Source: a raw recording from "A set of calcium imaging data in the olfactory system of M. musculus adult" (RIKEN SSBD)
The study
Two-photon GCaMP imaging in living adult mice of olfactory sensory neurons and of mitral/tufted cell dendrites in olfactory bulb glomeruli, under controlled nasal airflow. Series vary airflow rate, odor, dilution, and periodic versus continuous airflow.

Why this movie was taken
It is one trial of many. A tracheotomized mouse gets ethyl hexanoate 1:100 (inferred from the file label) for 12 s, with artificial sniffing at one cycle per 0.6 s (inferred). The indicator is GCaMP3; mitral/tufted dendrites as the source is inferred. Onset at about 55 s is not recorded but inferred from sampled trials of the series, so the end would be near 67 s. Both panels show the same 346 x 24 µm strip, 0.66 µm per pixel. Top: fluorescence (gray, gamma 0.8, lightly smoothed). Bottom: dF/F against the mean of 48-53 s, 4 µm blur; black no change, red to yellow to white increase (clipped at +150%), blue to cyan decrease. 293 frames, 0.096 s apart, each the mean of 3 scans, cover 48.0-75.9 s of an 81 s recording. There is no motion or bleaching correction, and detector offset is not subtracted, so drift can mimic signal. No structures are labelled.

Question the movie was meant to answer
Does fluorescence in this strip change around the odor period, where, in which direction, and with any relation to the sniff cycle?

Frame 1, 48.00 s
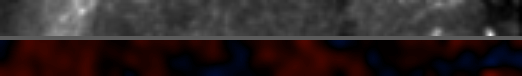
The strip crosses the glomerular layer of a living mouse's olfactory bulb, where the axons of sensory neurons that share one odorant receptor converge on the apical dendrite tufts of a few mitral and tufted cells. Odor binding in the nose drives these axons to release glutamate; the tufts depolarize, calcium enters, and GCaMP3, presumably in the mitral/tufted dendrites, brightens. Periglomerular and short-axon cells inhibit the same circuit, so a glomerulus can be excited, suppressed or left unchanged. Because the tracheotomy separates breathing from nasal airflow, the experimenter sets the sniff, about one per 0.6 s. Ethyl hexanoate, a fruity ester, will test which tufts respond and whether they follow that rhythm; GCaMP3's slow decay may blur single cycles.

The tissue is now in its pre-odor state, about 7 s before the inferred onset. Resting fluorescence is uneven, with brighter, streaked neuropil toward one end, dimmer mottled neuropil between, and a few compact bright spots near a dark gap at the other end, perhaps processes or small somata and a vessel. Two territories sit slightly above the baseline mean, the streaked neuropil and a stretch of the dim neuropil, each by about 6%; elsewhere the patchwork of rises and dips looks like noise. A rise that fills a whole territory could be the tail of an airflow-driven transient, but one frame cannot show that. Glomerular borders cannot be assigned yet.

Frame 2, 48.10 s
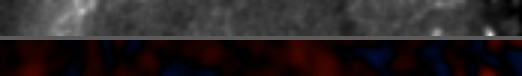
The tufts in the brighter, streaked neuropil begin to lose calcium together: their GCaMP3 signal slips from about 6% above the baseline mean to about 1% in this tenth of a second, about one sixth of an inferred sniff cycle. The change covers the territory rather than scattered patches, while the streaks and the compact spots near the dark gap keep their form.

The slightly raised stretch of dim neuropil does not fall yet, and the remaining weak patches rearrange as noise would. GCaMP3 typically takes several hundred milliseconds to decay after calcium falls, so a small partial drop in one frame fits the tail of an earlier transient. It is still only a few percent, and noise or slight tissue movement could produce it; showing an airflow-driven signal would need the same tufts to rise and fall together over several cycles.

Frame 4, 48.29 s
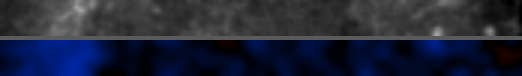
The tufts in the brighter, streaked neuropil are probably losing calcium together. Their GCaMP3 signal drops below the baseline mean by 48.19 s and further by 48.29 s, to about 13% below it, across a continuous territory with a fairly sharp edge toward the dimmer neuropil. Such a shared fall suggests that these dendrites belong to one glomerulus, though its border remains a guess.

Because the baseline averages several inferred sniffs, a dip can simply be the trough between airflow-driven transients. In other work, about half of all glomeruli receive airflow-driven input without odor, because some sensory neurons respond to mechanical stimulation (reviewed in PMC13116878). Active inhibition is also possible. Tissue movement is a real rival: the rest of the strip dips weakly, and the compact spot nearest the dark gap dims and shifts slightly. Recovery and repetition about every 0.6 s would favor sniff-coupled input, although paced tissue movement could repeat too.

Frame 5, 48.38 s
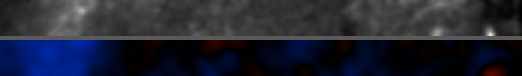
The tufts in the brighter, streaked neuropil stay low in calcium while most of the strip drifts back toward baseline. Their GCaMP3 signal sits about as far below the baseline mean as in the previous frame, with the same edge toward the dimmer neuropil, so the fall has levelled off or is near its floor. Elsewhere the weak, shared dip breaks up into small, scattered rises and falls.

This separation weakens whole-field movement or a detector change as the cause and favors a local one, such as a trough between airflow-driven inputs in one presumed glomerulus. Local tissue displacement remains possible, and inhibition cannot be excluded.

The compact spot nearest the dark gap brightens and sharpens. Because it is cut by the strip's edge and had just dimmed and shifted, it is probably moving in and out of the imaged strip rather than firing. Recovery of the streaked territory is still to be seen.

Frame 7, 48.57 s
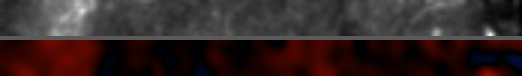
The tufts in the brighter, streaked neuropil take up calcium again, probably because a new pulse of sensory input has depolarized them together. Their GCaMP3 signal climbs from the trough to about baseline by 48.48 s and about 11% above it by 48.57 s, filling the same territory up to the same edge, while the streaks brighten in place. This is the recovery that a trough between inputs predicted, and it makes lasting suppression unlikely.

No odor should be present yet, so airflow itself may be the drive, through pressure-sensitive sensory neurons. The rise comes roughly 0.6 s after the small elevation at 48.00 s. That spacing fits one inferred sniff, but a single cycle cannot establish locking.

A stretch of dim neuropil next to the mottled tufts also rises, to about 8% above its mean, after dipping about 4% in the trough; the remaining neuropil changes by only 2-3%. The swing is therefore not confined to the streaked tufts, and a second glomerulus may share the airflow drive. Paced movement remains possible, though it would have to act on these two separate territories and spare what lies between.

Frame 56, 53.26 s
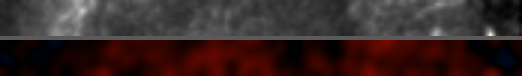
The presumed glomerulus in the brighter, streaked neuropil is still cycling before the inferred odor onset, with no lasting gain or loss of calcium signal over nearly 5 s. Within the latest 0.6 s, its GCaMP3 signal rises above the baseline mean, falls to a trough about 11% below it at 53.16 s and returns to about baseline by 53.26 s, with the same edge and a similar swing. The trough comes about 4.8 s after the first one, and the intervening troughs repeat every 0.60 s, so the tufts follow the inferred sniff. Repeated airflow-driven input to the mitral/tufted dendrites is the best explanation.

The compact spot nearest the dark gap also fades and returns, but on a rhythm of its own, about every 0.47 s, without following the streaked tufts. It is probably being carried in and out of the plane by tissue movement, perhaps breathing through the trachea or an undersampled heartbeat. Movement at that pace cannot produce a 0.6 s calcium cycle.

The rest of the strip cycles at 0.6 s too, with less than half the amplitude. The mottled and middle neuropil lead slightly: at 53.26 s they are already 6-9% above their mean while the streaked tufts are only recovering. Several glomeruli thus seem to share the airflow drive, with small differences in timing.

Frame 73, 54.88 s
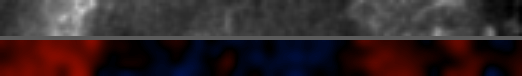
The presumed glomerulus completes another calcium cycle, then departs from its rhythm just before the inferred odor onset. Its tufts are in a trough at 54.31-54.40 s, about two inferred sniffs after the last trough and ten after the first, in keeping with the 0.6 s rhythm. GCaMP3 signal recovers to about baseline by 54.50 s, rises modestly above it, and slips slightly below by 54.78 s. Instead of continuing down, it jumps to about 14% above baseline at 54.88 s, within the same edge.

This could be the first odor-driven input, since the onset is only inferred, but one frame cannot separate that from an irregular airflow pulse or movement. The mottled neuropil toward the dark gap also rises, while the neuropil between stays near or slightly below baseline, so the change is regional. The compact spot nearest the gap stays dim through the cycle, again without tracking the streaked territory, which speaks against shared movement. A response should persist or build over coming sniffs.

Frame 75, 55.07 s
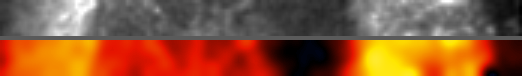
Odor-driven excitation is now very probably sweeping through this part of the bulb, in sequence. The streaked territory and the mottled neuropil beside the dark gap, already slightly raised at 54.88 s, climb steeply together by 54.98 s and further by 55.07 s. The mottled territory overtakes the streaked one in dF/F. The dim neuropil next to the streaked territory barely lifts at 54.98 s, then rises across most of its width, with fine processes and a small spot brightening.

This is far larger than the earlier airflow-linked swings, so 54.88 s was probably the response onset. These look like three glomeruli. The dim middle splits into this responding part and, beside the mottled tufts, a zone that stays quiet at baseline even though it swung with airflow before. Structures brighten in place beside that zone, arguing against movement.

The middle tufts lag by about 0.1 s, which may reflect weaker receptor affinity: high-affinity receptors are thought to drive their neurons earlier in a sniff (PMC5684307). Delayed recruitment through the local circuit is also possible.

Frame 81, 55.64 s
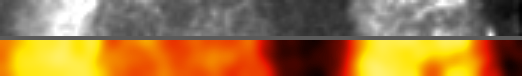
The three presumed glomeruli now follow the odor with different rhythms. The mottled tufts near the dark gap peak at 55.17 s, fall to a trough at 55.45 s still well above baseline, and climb again by 55.64 s. The dim middle tufts peak at 55.26 s, bottom at 55.55 s and begin to recover. Each second rise starts roughly one inferred sniff after the first, and the lag of about 0.1 s repeats, favoring a glomerulus-specific latency over a chance delay. Before odor these two territories swung almost together, so the lag seems to belong to the odor response rather than to a fixed delay in the airflow.

The streaked tufts instead climb until 55.45-55.55 s, to roughly twice their resting signal, and hold with little dip. Indicator decay alone is a poor explanation, since this territory fell quickly between airflow pulses before odor. Its input probably lasts through the cycle, or calcium clears slowly after strong drive.

The compact spot by the gap returns, so slight tissue movement continues, but it would not easily produce three time courses. The quiet zone rises only faintly, perhaps from scattered or out-of-focus light.

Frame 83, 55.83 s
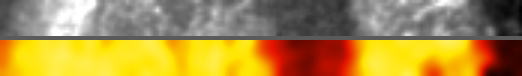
The tufts of the dim middle territory take up calcium steeply during the second odor-driven cycle, almost certainly because another pulse of sensory input has reached them. Their GCaMP3 signal climbs through 55.74 s and by 55.83 s nearly matches the dF/F of the two neighboring active territories, while fine processes and small spots brighten in place. The mottled tufts crest at 55.74 s and are already slipping by 55.83 s, so the middle tufts again trail them. The streaked tufts stay high. A narrow, less responsive seam persists within the middle territory, so it may hold two glomeruli or subcompartments.

The quiet zone rises faintly across its width as its neighbor climbs, most at its two borders. Scattered or out-of-focus light remains likely, though weak activity of its own is possible.

Within the mottled territory, a compact bright spot stays well below its surroundings in dF/F; it may be a less responsive cell or process. The spot by the gap fades again, consistent with continuing slight movement.

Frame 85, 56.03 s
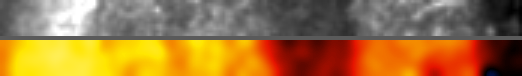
The mottled tufts near the dark gap enter the falling phase of their second odor cycle, most likely because sensory input wanes between inferred sniffs and the dendrites clear calcium. Their dF/F drops unevenly by 55.93 s, then across the whole territory by 56.03 s, though still well above baseline. This low comes about 0.6 s after the trough at 55.45 s, as sniff-locked drive predicts, but the floor may not yet be reached. Inhibition by periglomerular cells could steepen the fall; this movie cannot show it.

The middle tufts hold through 55.93 s and only then start to slip, patchily, so they trail their mottled neighbor on the way down as well as up. Their less responsive seam widens, which modestly supports a subdivision there. The streaked tufts stay high, consistent with prolonged input, although GCaMP3 nearing saturation could also flatten their cycle.

The quiet zone dims slightly as the neighboring territories fall, which still fits stray light.

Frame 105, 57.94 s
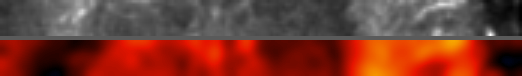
The three presumed glomeruli now adapt to different degrees while odor should still be flowing. The streaked tufts have lost nearly all their extra calcium: their GCaMP3 signal, the strongest at 56.03 s, shows no clear peak through the latest inferred sniff and sinks to about baseline by 57.94 s. The middle tufts still cycle, but with a lower peak. The mottled tufts peak strongly at 57.46 s, bottom at 57.84 s and rise again. The middle peak follows theirs by about 0.2 s, so the lag persists.

Because the mottled tufts keep responding and the streaks stay in place, loss of airflow, bleaching or movement explains this poorly. Sensory neurons for the streaked glomerulus may desensitize or enter depolarization block under strong drive; presynaptic or lateral inhibition could also contribute. Its high plateau was therefore transient, not a sustained response.

The quiet zone rises while the mottled tufts fall, peaking near or just after the middle tufts. This argues against stray light from the mottled side, but leaves light from the middle tufts or weak, late activity of its own.

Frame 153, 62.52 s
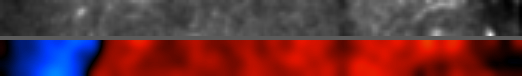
The streaked tufts have swung from excitation to deep, steady suppression while odor should still be flowing. Their GCaMP3 signal crosses below the pre-odor mean at about 58.1 s and by now lies some 25% under it, barely changing through a full inferred sniff, so the airflow-linked cycle is gone too. The streaks have largely faded, but a compact spot among them stays in place and the neighboring tufts remain above baseline across a sharp edge, which argues against movement or bleaching. Resting fluorescence there probably included airflow-driven calcium, now lost. Depolarization block or desensitization of the sensory neurons could silence both drives. Strong inhibition is an alternative: in other mitral/tufted imaging, responses that fall at high concentration are typical and were modelled by inhibition within and between glomeruli (PMC11908152).

The mottled tufts cycle throughout, most recently from 62.05 s to a peak at about 62.24-62.33 s. The middle tufts do not adapt in one direction: their response wanes to about 5-10% near 60 s, then returns to about 35% from 61.2 s, still following the mottled tufts by about 0.1 s with a smaller swing.

The formerly quiet zone joins that return one sniff later, peaking at 61.76 s and matching or exceeding the middle tufts beside it. Stray light from dimmer neighbors cannot do that across its width, so it is more likely a separate glomerulus recruited late in this trial.

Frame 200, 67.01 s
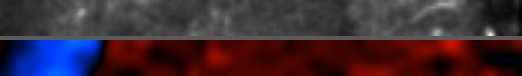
The odor drive is probably ending: the mottled and middle tufts complete another odor-locked calcium cycle, then miss the next. The mottled tufts peak strongly at 66.44-66.54 s, seven inferred sniffs after their 62.24-62.33 s peak, and the middle tufts crest slightly later. Both then fall to just above baseline. By 67.01 s the mottled tufts should be nearing another peak, yet they stay low. The first response at 54.88 s plus 12 s predicts odor loss at about this time; a stopped airflow or one irregular sniff could look the same.

The middle tufts had faded once more, to about 5% near 64.6-65.2 s, before recovering to about 30% in the last two odor sniffs, while the mottled tufts cycled steadily. Their input or its inhibition therefore waxes and wanes over seconds. The formerly quiet zone has dropped to weak cycles of about 5-10% and does not share this second recovery, which supports a separate glomerulus, perhaps adapting or inhibited; part of its faint rise may be stray light.

The streaked tufts remain suppressed and show no airflow cycle. Return of that cycle in clean air would show whether their silence depended on odor.

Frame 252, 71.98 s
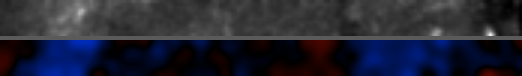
The streaked tufts are emerging from suppression and have probably regained their airflow-linked calcium cycle, so their silence depended on odor. Their GCaMP3 signal lifts slightly as the odor response ends, stays near 20% below the pre-odor mean until about 70.9 s, then begins to cycle, with partial peaks at 71.22 s and 71.70-71.79 s and a fall again by 71.98 s. The streaks have reappeared, but recovery is incomplete. Sensory neurons leaving desensitization or depolarization block, or fading inhibition, would each explain it. The two peaks lie about one sniff apart, which fits airflow drive better than tissue movement.

Airflow therefore persists, and loss of odor, rather than a stopped airflow, ends the mottled and middle responses. The middle tufts now hover slightly below baseline.

The formerly quiet zone instead stays active after the odor. It keeps rising in brief pulses timed to the sniff, strongest at 68.35 s (about 18%) and fading by about 70.7 s, alone between neighbors at or below baseline, so this cannot be stray light. Release from lateral inhibition or lingering odor at a sensitive receptor could drive it.

The mottled tufts undershoot within about a second of their last response and hold about 10-12% below baseline, their curved process faded. This may reflect lingering inhibition or loss of resting input from adapted sensory neurons. So abrupt a start, limited to this territory, argues against bleaching; a focus shift or odor-evoked vessel dilation could contribute.

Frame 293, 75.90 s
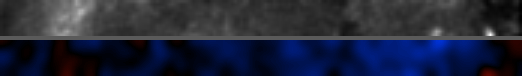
The streaked tufts have recovered a pre-odor-like calcium cycle, which shows that their suppression was reversible; two other trials of this field show the same loss and return around odor, which ties it to the stimulus. Their GCaMP3 signal peaks above the pre-odor mean at 75.42 s, slips slightly below by 75.71-75.80 s and is back near it by 75.90 s. The peak falls about six inferred sniffs after the partial one at 71.70-71.79 s, so the rhythm held. The compact spot by the gap stays bright and does not follow this swing, which favors airflow-driven input over movement.

The timing has changed, however. Before odor the streaked tufts crested about 0.1 s after the mottled ones; now they crest about 0.1 s before the small swings that have returned there. Recovering sensory neurons may fire only early in each airflow pulse, or inhibition may cut the transient short. Neither can be seen here.

The mottled tufts remain about 10% below baseline on average, roughly 9 s after the inferred odor end. The other two trials show the same undershoot, starting each time as the response ends, so bleaching or chance focus drift is an unlikely main cause; lasting inhibition, reduced resting input or an odor-evoked vascular change fits better. The middle tufts and formerly quiet zone are only about 3-5% low, which slow drift could explain.

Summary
Sensory neurons sharing one odorant receptor drive the mitral/tufted tufts of one glomerulus, so calcium there reports that receptor's input as shaped by local inhibition. Before odor, the streaked tufts cycled every 0.60 s, probably with airflow (trough 48.29-48.38 s, peak 48.57 s), and the rest of the strip did so at less than half the amplitude. From 54.88 s, odor excited the streaked and mottled tufts, then the middle tufts about 0.1 s later. The streaked tufts plateaued near twice their resting signal until about 56 s, fell to near baseline by 57.94 s, and were about 25% below it by 62.52 s. The mottled tufts instead cycled with each sniff; the kymograph, near their border with the quiet zone, shows regular bands until about 66.5 s that weaken after the first sniffs. The middle tufts followed with a lag, waned near 60 s and 65 s, and returned each time. The quiet zone joined fully only at about 61.8 s, yet kept pulsing after the others stopped. Odor drive was lost by about 67 s. The streaked tufts then recovered their airflow cycle (from about 71 s), while the mottled tufts stayed about 10% below baseline.

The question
Yes: fluorescence changes around the odor period, and the movie answers this clearly for place, direction and timing. Increases fill the streaked, middle and mottled territories from 54.88-55.07 s; 55.64 s shows all three beside the quiet zone. The streaked territory then reverses to a decrease (about 58.1 s onward). A 0.60 s rhythm appears before odor and again afterwards in the streaked tufts, and during odor in the mottled and middle tufts (55.17-56.03 s, 62.05-62.33 s, 66.44-67.01 s) and along the kymograph. Tissue movement does not explain it: the compact spot by the gap moves about every 0.47 s before odor. Two other trials of this field repeat the excitation and reversal, the steady mottled cycle, the post-odor pulses and the undershoot. Sniff locking is still only partly answered, because no airflow trace is shown and the 0.6 s period is inferred from the label. Glomerular identity, the labelled cell type and the ester as the specific cause also remain unproven without a blank trial.

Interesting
First, the streaked tufts pass from the strongest early excitation to suppression that also abolishes their airflow cycle. The cycle returns afterwards, but about 0.2 s earlier relative to the mottled tufts than before odor. This could mean depolarization block or desensitization of sensory neurons, or strong inhibition. I am confident of the reversal and fairly confident of the shift, which all three trials show, not of the cause. A dilution series, imaging of the sensory axons and local blockade of GABA receptors could separate these.

Second, the middle tufts trail the mottled tufts by about 0.1-0.2 s during odor, but by only about 0.03 s before it. The lag therefore belongs to the odor response; receptor affinity or local-circuit delay could set it. It spans only one or two frames in single cycles but holds across many sniffs and all three trials. Faster scans with an airflow trace, at several concentrations, would test it.

Third, after odor the neighbors part: the mottled tufts undershoot while the quiet zone beside them pulses with the sniff until about 70.7 s. The undershoot starts as the odor response ends in every trial, which makes bleaching unlikely; lingering inhibition, reduced resting input or a vascular change remain possible. The pulses could be release from lateral inhibition or lingering odor. I am confident of both events, not of their causes. Odor-free trials, longer recordings, a calcium-insensitive reference dye and GABA receptor blockade would decide.

